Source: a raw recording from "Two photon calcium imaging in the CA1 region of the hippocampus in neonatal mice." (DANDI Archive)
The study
The authors image CA1 in unanaesthetised, head-fixed mouse pups 5 to 12 days old, usually while recording spontaneous movements. They ask how pyramidal cell and inhibitory interneuron activity relates to the pup's own movements, and whether that changes with age.

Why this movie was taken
It is one recording of many, collected across pups and ages; nobody chose it for what it shows, and it may be uneventful. Wild-type SWISS pup 190211_190220_0, postnatal day 9, no stimulus. GCaMP6s (AAV1, Syn promoter, injected into the ventricle at P0) is expressed in pyramidal cells and interneurons, with no marker separating them. One grey panel shows the CA1 pyramidal cell layer; brightening reports calcium rises in active neurons. Excerpt of raw frames 5546-6052 of 12500, three averaged per frame: 169 frames, about 0.35 s apart, 0 to 59.43 s. Pixels are nominally 1 µm after 2x enlargement. Long movements were recorded at 0.0-3.7, 7.8-18.5 and 48.9-59.4 s; unclassified movements at 21.7-22.8 and 28.7-29.9 s. The pup is not visible. The authors motion-corrected it, but movement can still shift the focal plane. Edges trimmed, lightly smoothed, fixed contrast; orientation may be rotated or mirrored.

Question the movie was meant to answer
When and where does fluorescence change among CA1 cells, and does it bear any relation to the recorded movements?

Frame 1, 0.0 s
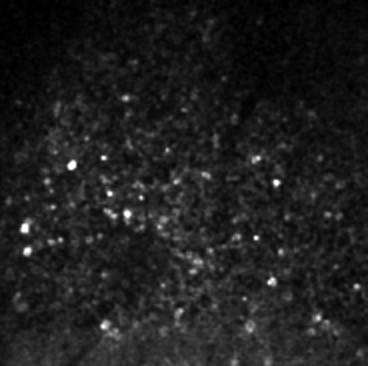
This is the CA1 pyramidal layer of a nine-day-old mouse, where densely packed excitatory pyramidal cells are mixed with far fewer inhibitory interneurons. When a neuron fires, calcium enters through voltage-gated channels and binds GCaMP6s. The indicator brightens within a fraction of a second and fades over a second or more, so each frame reports recent spiking rather than single spikes. In pups this young, twitches and longer movements send sensory feedback to the hippocampus, and in other work such movements are often followed by CA1 activity early in the first postnatal week. Local inhibition matures around this age and probably loosens that link. The recording asks whether these cells still change their calcium around the pup's spontaneous movements.

The excerpt opens during a recorded long movement, yet the layer shows no general activation: a few dozen compact somata stand out from a dim mesh of quiet cells and neuropil. The brightest could be firing, or could simply hold much indicator or resting calcium, which one frame cannot separate. Some cells appear as rings, as expected when GCaMP is excluded from the nucleus. The dim upper part of the field may lie outside the layer or express poorly, so its darkness does not prove silence.

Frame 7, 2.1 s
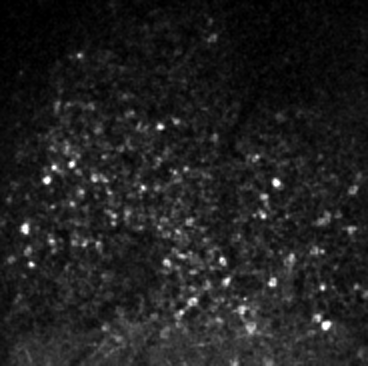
While the pup is still moving, different CA1 cells become active one after another, so the set of bright somata partly turns over without the whole layer switching on. One cell near the lower right brightens by about 0.7-1.1 s and stays bright. A cell on the left follows by about 1.4 s, and several lower-central somata join between about 1.1 and 2.1 s. Rises that persist across frames fit bursts of spikes, probably arriving through sparse, staggered inputs rather than one synchronous volley. Meanwhile a bright left-hand cell and a central one fade over 1-2 s, as expected when firing stops and calcium is cleared, so they were probably active at the start. Three other bright somata persist, still ambiguous between firing and high resting signal.

Some losses within one frame are too fast for GCaMP6s decay and suggest small focal shifts, although lasting landmarks hold position. With no quiet baseline yet, a link to movement is untested.

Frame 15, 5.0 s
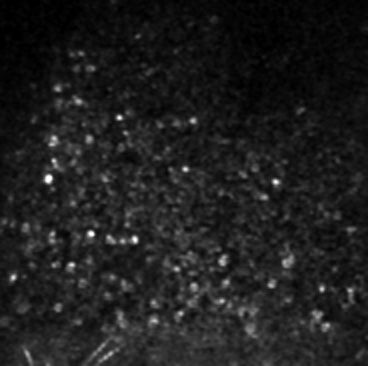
As the recorded movement ends at 3.7 s, the layer shows neither a common burst nor a general shutdown, and the set of bright somata keeps changing. In the left half, one cell near the edge fades over 2-3 s, slow enough for calcium clearance. Several somata above it appear around 3.5 s, then a lower group builds up from about 3.9 s, including a cell and a short row of neighbours that brighten over successive frames. These rises could be spike bursts in cells sharing input as movement stops.

However, straight processes, probably dendrites or axons, sharpen gradually along the lower-left margin while these somata appear. That suggests the tissue is also shifting in depth, bringing other cells into focus, so the gradual turnover described earlier may not be all firing. One bright soma on the left persists throughout, and one on the right dims but remains visible, so the shift is probably small or uneven. Its coincidence with the movement's end makes any movement-related activity hard to separate here.

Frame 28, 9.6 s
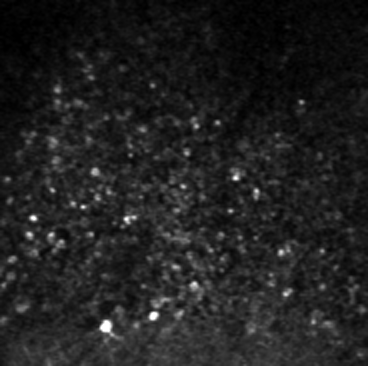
During the pause between movements, CA1 firing mostly subsides: the short row of left-hand neighbours and a persistently bright soma above it fade gradually from 5.0 to about 7-8 s. The straight processes below stay in focus until about 7 s, so these fades are probably calcium clearance after firing. This strengthens the case that the row's earlier rise was real activity and that the persistent soma was not simply rich in indicator.

Rest is not silent, however. A large soma at the lower-left margin lights up by 5.7 s, and a smaller upper-left cell peaks around 6.4-7.1 s, both before movement resumes at 7.8 s. The large soma, perhaps an interneuron given its size and marginal position, strengthens again by 8.8 s.

By 9.6 s, scattered left and central somata and a second marginal cell are bright, as a delayed response to movement might look. But the straight processes have vanished, so a focal shift could also have revealed some of these cells.

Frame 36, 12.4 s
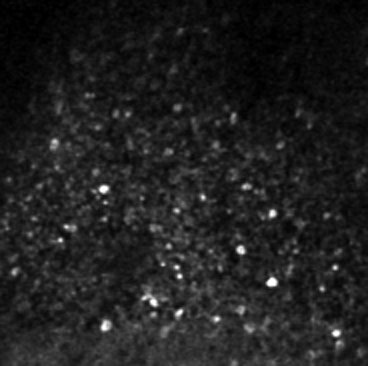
During the second long movement, CA1 fluorescence peaks near 10 s, about 2 s after movement onset, eases by 11 s, and then a scattered subset of cells fires strongly around 12 s. One right-hand soma builds up from about 11.0 s. Two others there are faint at 11.3 s and bright by 12.0 s, when a left-hand soma also lights up; a lower-right cell is strong by 12.4 s. These cells lie far apart while most neighbours stay dim, and the total number of bright somata stays near 40, so activity is being handed over more than added. Shared input probably brings only some cells to fire bursts.

The 10 s peak has a lag that would fit a delayed response to movement, but the focus was shifting: between 9.9 and 10.6 s, the large marginal soma lost its visible process while a curved process appeared on the right. That clouds both this peak and the left-hand cells' fading. A short process on the right and a lower-central pair of somata persist from 11.3 to 12.4 s, making real calcium rises the likelier explanation for the later brightening. Those rises come over 3 s after movement onset, too late for a simple onset response, though a movement within the bout could have driven them.

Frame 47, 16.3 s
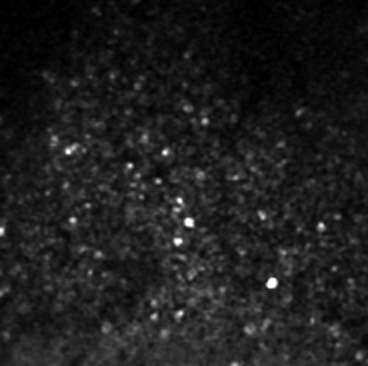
Still within the long movement, CA1 activity ebbs and then passes to different cells, so ongoing movement does not hold one group active. Most cells recruited around 12 s fade over 1-2 s: the left-hand soma dims steadily to 14.9 s, and a right-hand one stays bright to 13.8 s before declining. Such staggered fading fits calcium clearance after bursts that ended at different times, supporting real firing in that recruitment.

Other cells take over by 13.8 s, including central, lower-central and far-left somata. The lower-central cell vanishes between 14.1 and 14.9 s as the surrounding texture changes, so a focal shift may have cut its signal short.

After a lull, three central somata become bright between 15.6 and 16.3 s, as do cells near both sides. Nearby lower-central and right-hand somata hold position, so shared excitatory input probably recruited this subset, although whether the rise lasts is not yet visible.

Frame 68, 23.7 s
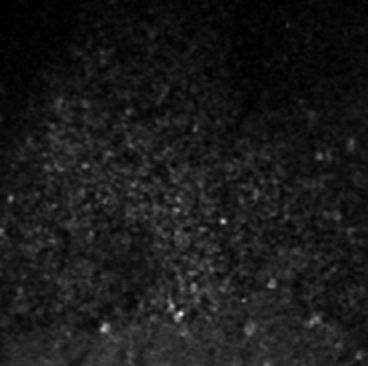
CA1 settles into its quietest state so far as the movement ends at 18.5 s. The central somata recruited near 16 s fade one after another, the first already dim at 17.7 s and its neighbour by 18.7-19.8 s, so their activity was ebbing before movement stopped. The bright lower-right soma follows, declining to a faint but still visible cell by about 21-23 s. These cells dim in place beside a steady lower-central soma, which favours calcium clearance after firing over loss of focus and supports the earlier recruitment as real.

A few cells still fire at rest: an upper-field soma and a lower-central one brighten by 19.8 s, then fade. The short movement at 21.7-22.8 s brings no widespread activation, but the large lower-left marginal soma, the cell that fired from 5.7 s, brightens again, climbing slightly from 21.9 s and sharply by 22.6 s. It could be responding to that movement, though it began its earlier burst at rest and one coincidence cannot show a link. A central soma that rises from 23.3 s and is bright at 23.7 s may be starting a transient.

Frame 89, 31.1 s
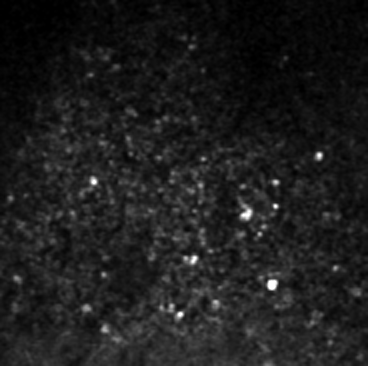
A scattered subset of CA1 cells fires strongly around and just after the short movement at 28.7-29.9 s, a candidate for movement-related activity, but the layer had already brightened by a similar amount at rest about 3 s before that movement. In that earlier event, a few left-central somata light up at about 25.1 s and a lower-right marginal soma by 25.5 s, then many left and central cells brighten slightly, peaking at 26.2 s and subsiding by about 27.5 s. The bright lower-central pair holds its place, so this is probably a weak wave of firing, although one fine process beside it blurs. The central soma seen at 23.7 s fades gradually from 24.1 s.

Around the movement, a right-central soma is brighter from 28.3 s, so its rise began before movement was recorded. Others follow by 29.7 s, and by 31.1 s a left soma, a lower-central pair and a lower-right cell are strong. That last cell stayed a dim ring through 29.7 s, then filled in place by 30.4 s, which favours a real calcium rise, probably from a burst. Sensory feedback could have driven this, but chance remains possible given the event at rest. The large lower-left marginal soma that rose near the previous short movement peaks again at 29.7 s, a suggestive repeat. The fine lower-central process is lost at 31.1 s, which clouds the newly appearing cells.

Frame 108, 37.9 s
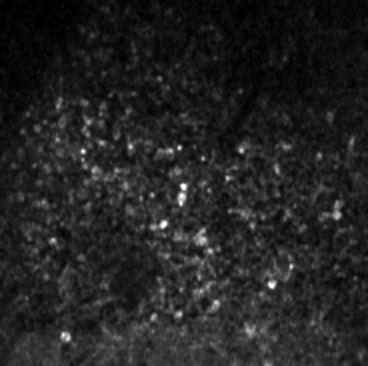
CA1 activity broadens after the short movement instead of simply dying away, then ebbs and rises again, all without recorded movement. The right-central and left somata that rose near the movement fade over about 1-2 s, and the lower-right cell dims more slowly, to a weaker signal by about 34.7 s. These declines in place fit calcium clearance and strengthen the case that the 31.1 s activity was real firing. Meanwhile an upper-left group, a left-central pair and a lower-central row brighten, and the number of bright somata nearly doubles between 31.1 and 33.3 s. This peak comes over 3 s after the movement ended, late for simple sensory feedback, so internally generated input may drive it. The straight lower-left processes sharpen gradually at the same time, so a slow depth drift may contribute.

After a lull near 36 s, a right-margin soma that switched on by 35.0 s is still bright until about 36.8 s and then fades, a probable burst at rest. By 37.9 s a central group and a left-central soma are newly bright, 8 s after the last movement, perhaps through shared input. Surrounding texture changes then too, so a focal shift may contribute, although the lower-right cell stays in place. A smaller lower-left marginal soma also lights up, set apart from the large one that rose around both short movements, which stays dim.

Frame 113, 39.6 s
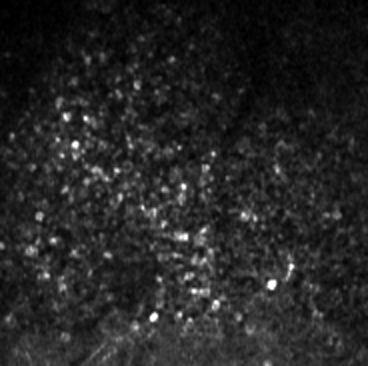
CA1 now reaches its strongest activity so far, and does so at rest, about 8-10 s after the last recorded movement, strengthening the case that this layer generates activity without movement. Fluorescence climbs across the layer, in dim cells and neuropil as well as bright somata, to a plateau by about 38.6 s, and the number of bright somata rises by over half between 37.9 and 39.6 s. Within this swell the strongest cells join in sequence. A soma near the lower-central margin jumps in brightness by 38.2 s. Three left-hand somata and a right-central one are clear by 38.6 s, and the lower-right cell, which also fired after the 28.7-29.9 s movement, intensifies in place by 38.9 s. A layer-wide swell with staggered strong cells fits shared but loosely timed internal input.

Meanwhile the lower member of the central pair, a neighbouring central soma and the lower-left marginal soma fade over 1-2 s, consistent with calcium clearance after bursts; this supports the 37.9 s central activity as real firing.

A lower-central cluster brightens from 39.3 s. Straight processes sharpen along the lower margin by 39.6 s, so a depth shift may contribute to these latest appearances.

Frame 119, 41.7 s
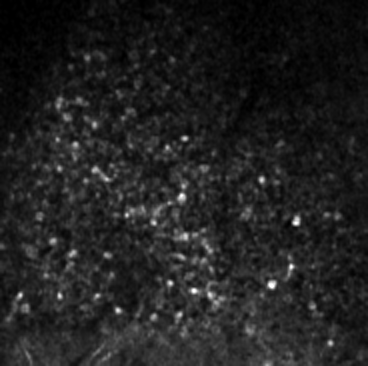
The swell of CA1 activity at rest reaches its largest number of bright cells near 40.3 s and then winds down, losing about a third of them by 41.7 s, some 12 s after the last recorded movement. New cells still join as others fade. A right-hand soma and two lower-central somata appear at 40.3 s. The right-hand cell strengthens until about 41.0 s and stays bright, whereas the lower-central pair peaks around 40.7-41.0 s and is already dimming by 41.7 s, so burst length probably differs between cells. A right-central soma and one above the central group follow by 41.0 s. The left-hand somata and lower-central marginal cell that fired near 38-39 s fade over about 2 s, as calcium clears.

The straight lower processes, the curved right-hand process and the lower-right soma stay in view throughout, so firing explains this turnover better than a depth shift. A central soma brightens by 41.4 s as a fine process beside it becomes clearer, possibly its own dendrite filling with calcium, though local focus could also reveal it. Staggered onsets again suggest loosely timed internal input.

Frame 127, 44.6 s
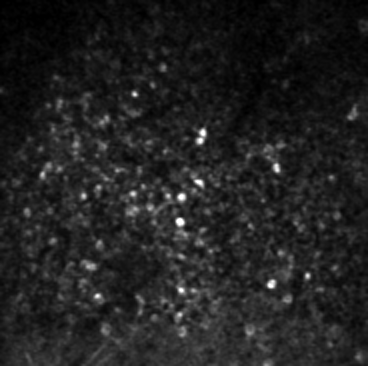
CA1 goes briefly quieter and then recruits a new central group at rest, more than 13 s after the last recorded movement ended and over 4 s before the next. The right-hand soma fades from 42.1 s and is almost gone by 44.2 s, and the lower-central cells also dim, as calcium clears after their bursts.

A central soma, dimmer at 42.8 s, then brightens sharply by 43.2 s. The cell just below it switches on by 43.5 s, and an upper-central pair follows between 43.5 and 44.2 s. The landmark processes barely change through 43.5 s, so these early rises are probably real bursts, their staggered onsets again fitting loosely timed internal input. The fine process beside the central soma fades as the soma brightens, which weakens my suggestion that it was this cell's dendrite filling with calcium.

The lower-right cell dims, then rebrightens in place at 44.6 s. Ring-shaped somata emerge along the lower margin as the straight processes weaken, so a depth shift may explain other newcomers at that time.

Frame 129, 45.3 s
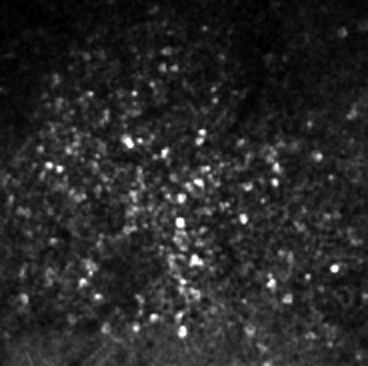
CA1 now recruits its broadest group so far, at rest, about 15 s after the last recorded movement and well before the next. The number of bright somata roughly doubles within 0.7 s, from about 48 to over 90, while the already active central somata stay bright. A far-right soma in the lower field, a left-hand soma and a right-central soma are clear by 44.9 s. By 45.3 s an upper-left pair, a lower-central cluster, a second left-hand cell and right-hand somata have joined or strengthened.

This near-synchrony across distant cells suggests a shared excitatory volley, probably an internally generated network burst; in other CA1 imaging, such bursts peak in the second postnatal week, after inhibition has become effective (PMC9762703). Dim tissue brightens together on both sides of the field, and one ring-shaped soma at the lower margin fills in while neighbouring rings keep their shape and the short lower-central process stays visible, favouring real calcium rises. However, the fine central process is lost by 44.9 s and the pattern of dim cells changes between 44.6 and 44.9 s about as much as during many movement frames, so a depth shift probably reveals some newcomers and may exaggerate the count.

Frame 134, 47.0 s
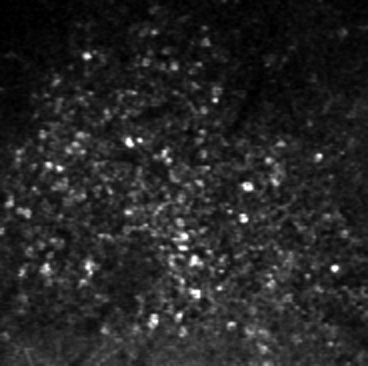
The broad event at rest builds to its peak near 46.0 s, with roughly 100 bright somata, and then eases slowly as its first central cells wind down and others take over, still about 2 s before the next recorded movement. The vertical line of central somata and the lower-margin soma fade in place over 1-1.7 s while the lower-central cluster and far-right soma stay bright. That matches calcium clearance after bursts and supports the 45.3 s recruitment as real firing.

New cells join in sequence. A lower-central soma and one near the lower margin strengthen by 45.6 s, a right-central soma builds from 46.0 to 46.3 s and stays bright, and another lower-central soma fills in place by 46.3-46.7 s. An upper-left soma and a lower-left one also rise from about 46.3 s. Recurrent excitation or prolonged internal input probably spreads the firing over seconds, so a single synchronous volley now seems too simple.

From 46.7 s, curved processes emerge in the centre and then on the right, so a depth shift may contribute to the latest changes.

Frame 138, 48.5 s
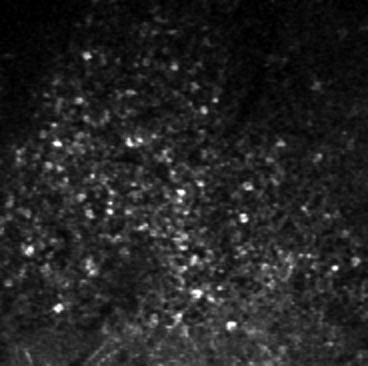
CA1 continues to hand activity to new cells in the last second or so before the next recorded movement at 48.9 s. Feedback from that movement therefore cannot have driven these rises, though unrecorded small twitches or activity preceding movement remain possible. A lower-left soma is clear by 47.4 s and stays bright. Another, nearer the lower margin, builds steadily from a faint signal at 47.4 s to strong at 48.5 s, as expected when calcium accumulates during a burst. A central soma and a left-hand one join by 47.8 s, and a short column of left-central somata fills in one after another by 48.1 s.

Meanwhile, a right-central soma, the left-hand pair and a lower-margin cell dim in place over about 1.5 s, probably through calcium clearance, as several bright somata persist. This extends the staggered turnover of the broad event at rest. Straight processes sharpen along the lower margin from 47.8 s, so a depth shift may reveal some newcomers, although the steadily building soma looks more like real firing.

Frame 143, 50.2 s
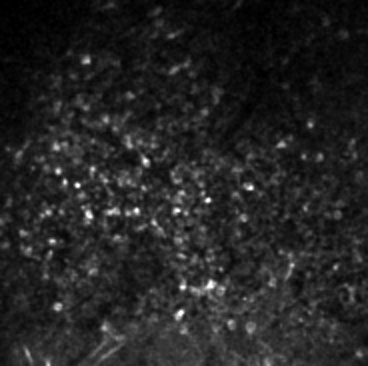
CA1 meets the onset of the long movement at 48.9 s with continued turnover rather than a layer-wide burst, as the group active at rest winds down. The two lower-left somata that fired before the movement dim while keeping their positions, and the soma near the lower margin fades to a ring by 50.2 s, consistent with calcium clearance after bursts. One left-central soma is already bright at 48.8 s, just before movement, and stays so. To its right, a short row of somata strengthens in sequence from 49.2 to 50.2 s, perhaps through movement feedback or the internally generated activity already under way.

The movement probably also shifts the tissue in depth. Between 49.2 and 49.5 s a bright lower-central soma drops abruptly as its neighbour appears, too fast for GCaMP6s clearance. The curved right-hand process then sharpens, and elongated processes emerge in the upper and left field by 50.2 s. New cells in these last frames therefore cannot be credited securely to movement-driven firing.

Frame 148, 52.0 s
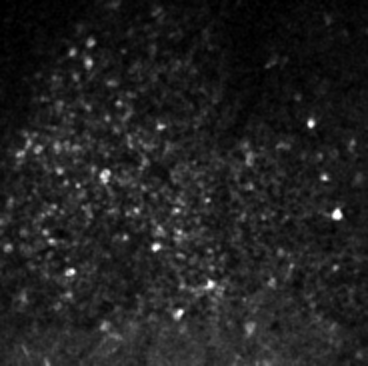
Early in the long movement, CA1 hands activity to a few widely spaced cells, while the left-central group that was firing at its start winds down. The clearest recruit is a right-margin soma that was a dim ring at 50.2 s. It fills in place by 50.6 s, is among the brightest cells by 50.9 s and stays bright, as expected when a burst loads the cytoplasm with calcium. It is the same soma that fired at 35-37 s, when no movement was recorded, so its bursts do not require movement. A left-central soma and one higher on the right also brighten by 50.6 s, a lower-left soma and one in the upper centre by 50.9 s, and a lower-central soma only by 52.0 s. These onsets, from about 1.7 s after movement began, could reflect sensory feedback, but similar staggered recruitment occurred at rest.

The short row of left-central somata dims over 1-1.5 s, consistent with calcium clearance. The straight lower processes weaken from 50.9 s and somata look smeared at 51.3-51.6 s, so tissue motion may account for part of the dimming and for the upper-left trio that emerges then.

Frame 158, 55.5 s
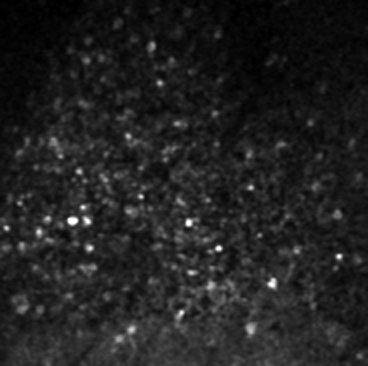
Well into the long movement, CA1 passes activity from one scattered group to another, still without a layer-wide burst. The right-margin soma recruited early in the bout dims in place from 52.0 s to a ring by 53.8 s and stays a ring at 55.5 s. That matches calcium clearance and confirms its earlier rise as a real burst. A lower-central soma stays bright until 53.1 s and then fades, while its neighbour toward the lower margin holds bright longer, so burst lengths differ.

The straight lower processes vanish between 53.1 and 53.8 s as an oblique process appears on the lower right, so a central soma new at 53.8 s may have come into focus. A left-hand pair lights up by 54.5 s and stays bright while the oblique process remains, favouring real firing by neighbours, perhaps with shared input. By 55.5 s a lower-right soma strengthens in place and several others join, though that process fades too. Movement feedback could contribute, but this turnover resembles the activity at rest.

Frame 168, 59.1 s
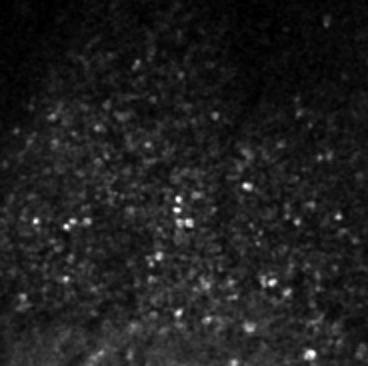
CA1 falls to a lull about 8 s into the long movement, then recruits a compact central group while movement is still being recorded, so movement again fails to hold one group active. By 57.3 s the central soma has faded and few cells beyond the left-hand pair and lower-right soma are strong, although a right-margin soma, the one that fired early in this bout, is lighting up again.

The central soma rebrightens by 58.0 s together with a cell above it, and two close neighbours join by 59.1 s. A lower-central pair, faint at 58.4 s, strengthens over the same period. A steady soma near the lower margin favours real bursts, with nearby cells probably sharing input. Meanwhile the left-hand pair dims in place over 1-2 s, fitting calcium clearance.

An upper-right structure appears from 57.3 s and a lower-margin process comes and goes, so a depth shift may explain other newcomers, such as the bright lower-right marginal soma. Across this excerpt, staggered recruitment occurs both during movement and at rest; the broadest event came at rest, so no consistent link to movement is shown.

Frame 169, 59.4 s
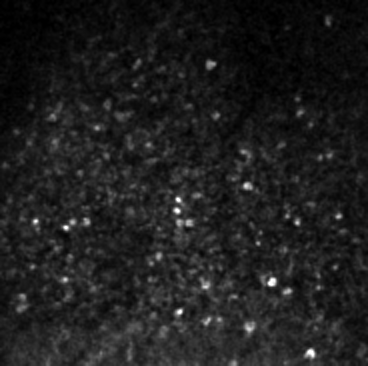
The central CA1 group is still active in the last frame, so its recruitment outlasts a single frame. The upper two somata stay bright in place, which supports real bursts, while the right member of the pair below dims slightly, a change too small to call the end of its firing. On the lower right, one soma looks brighter and fuller as its immediate neighbour weakens, perhaps because spiking continues in one cell and not the other.

A soma in the upper field, barely visible at 59.1 s, is now distinct. GCaMP6s can rise this quickly after a burst, but the lower-margin process fades in the same 0.35 s, so a small depth shift could also have revealed it, and no later frame can decide.

The excerpt stops here with movement still recorded, so whether the movement itself ends is unknown. The layer shows no common burst in these last frames, and any response to the movement's end would fall outside them, so the conclusion stands: staggered, sparse activity with no consistent link to movement shown.

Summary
In neonatal CA1, excitatory input and local inhibition determine which neurons fire. Spike-driven calcium entry brightens GCaMP6s, and calcium clearance dims it over a second or more. Throughout this excerpt, small scattered groups of cells brightened, then faded as others took over; many cells stayed dim even at the peaks. During the long movement at 7.8-18.5 s, fluorescence peaked near 10 s, groups of cells rose near 12 and 16 s, and the layer was quietest at about 24 s. Activity then came in four swells outside recorded movement, peaking near 26, 33, 39-40 and 46 s. The last was the largest, roughly doubling the bright somata within 0.7 s, with turnover continuing to 48.5 s. Between the first two, several distant cells brightened around 29-31 s, near a short movement. The final long movement brought staggered activity, a lull near 57 s and a central group at 58.0-59.4 s. Cells that brightened and faded in place probably fired bursts, driven by loosely timed shared input. Depth shifts probably explain some other changes.

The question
The movie answers this partly. Fluorescence clearly changes in scattered somata across most of the field, mostly over seconds. It shows no consistent link to movement: on average about as many somata were bright during movement (40) as outside it (39). Recruitment near 29-31 s fits movement feedback, although one cell rose from 28.3 s, before it, and a swell of similar size came at rest at 26 s. The rise near 10 s followed movement onset by 2 s, but with a focal shift. The onset at 48.9 s brought no common burst, and the broadest event came about 15 s after the last recorded movement. One minute cannot settle this: in another recording of this pup, mean fluorescence was about 8% higher during movement. A weak or cell-specific relation remains possible, as does internally generated activity.

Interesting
1. The four swells at rest are spaced 6-7 s apart and mostly grow. They resemble the network bursts that peak in CA1 in the second postnatal week (PMC9762703). The swells are fairly secure, though a depth shift may inflate the largest; regular spacing is uncertain from four events. Test for a preferred interval across all 12,500 frames, excluding movement.

2. The large lower-left marginal soma fired around both short movements (22.6 and 29.7 s), yet began a burst at rest at 5.7 s and stayed weak in the last long movement. The right-margin soma burst at rest (35-37 s) and during movement (50.6-53 s). Each could be a pyramidal cell or an interneuron. Test with GAD67-Cre-driven tdTomato and movement-triggered averages per cell.

3. Three central somata are active together at 16.3 s and again at 59.4 s. They do not always fire together: one of them fired alone from about 54 s. A shared-input assembly has low confidence. Test whether they co-fire above chance at matched depth.

4. Straight lower-margin processes are clear at 4-7 and 40-42 s but faint both during movement (10-18 s) and at rest (19-30 s). Their absence therefore does not mark movement; it probably reflects slower depth drift. Test with a calcium-insensitive red reporter or fast volumetric imaging.

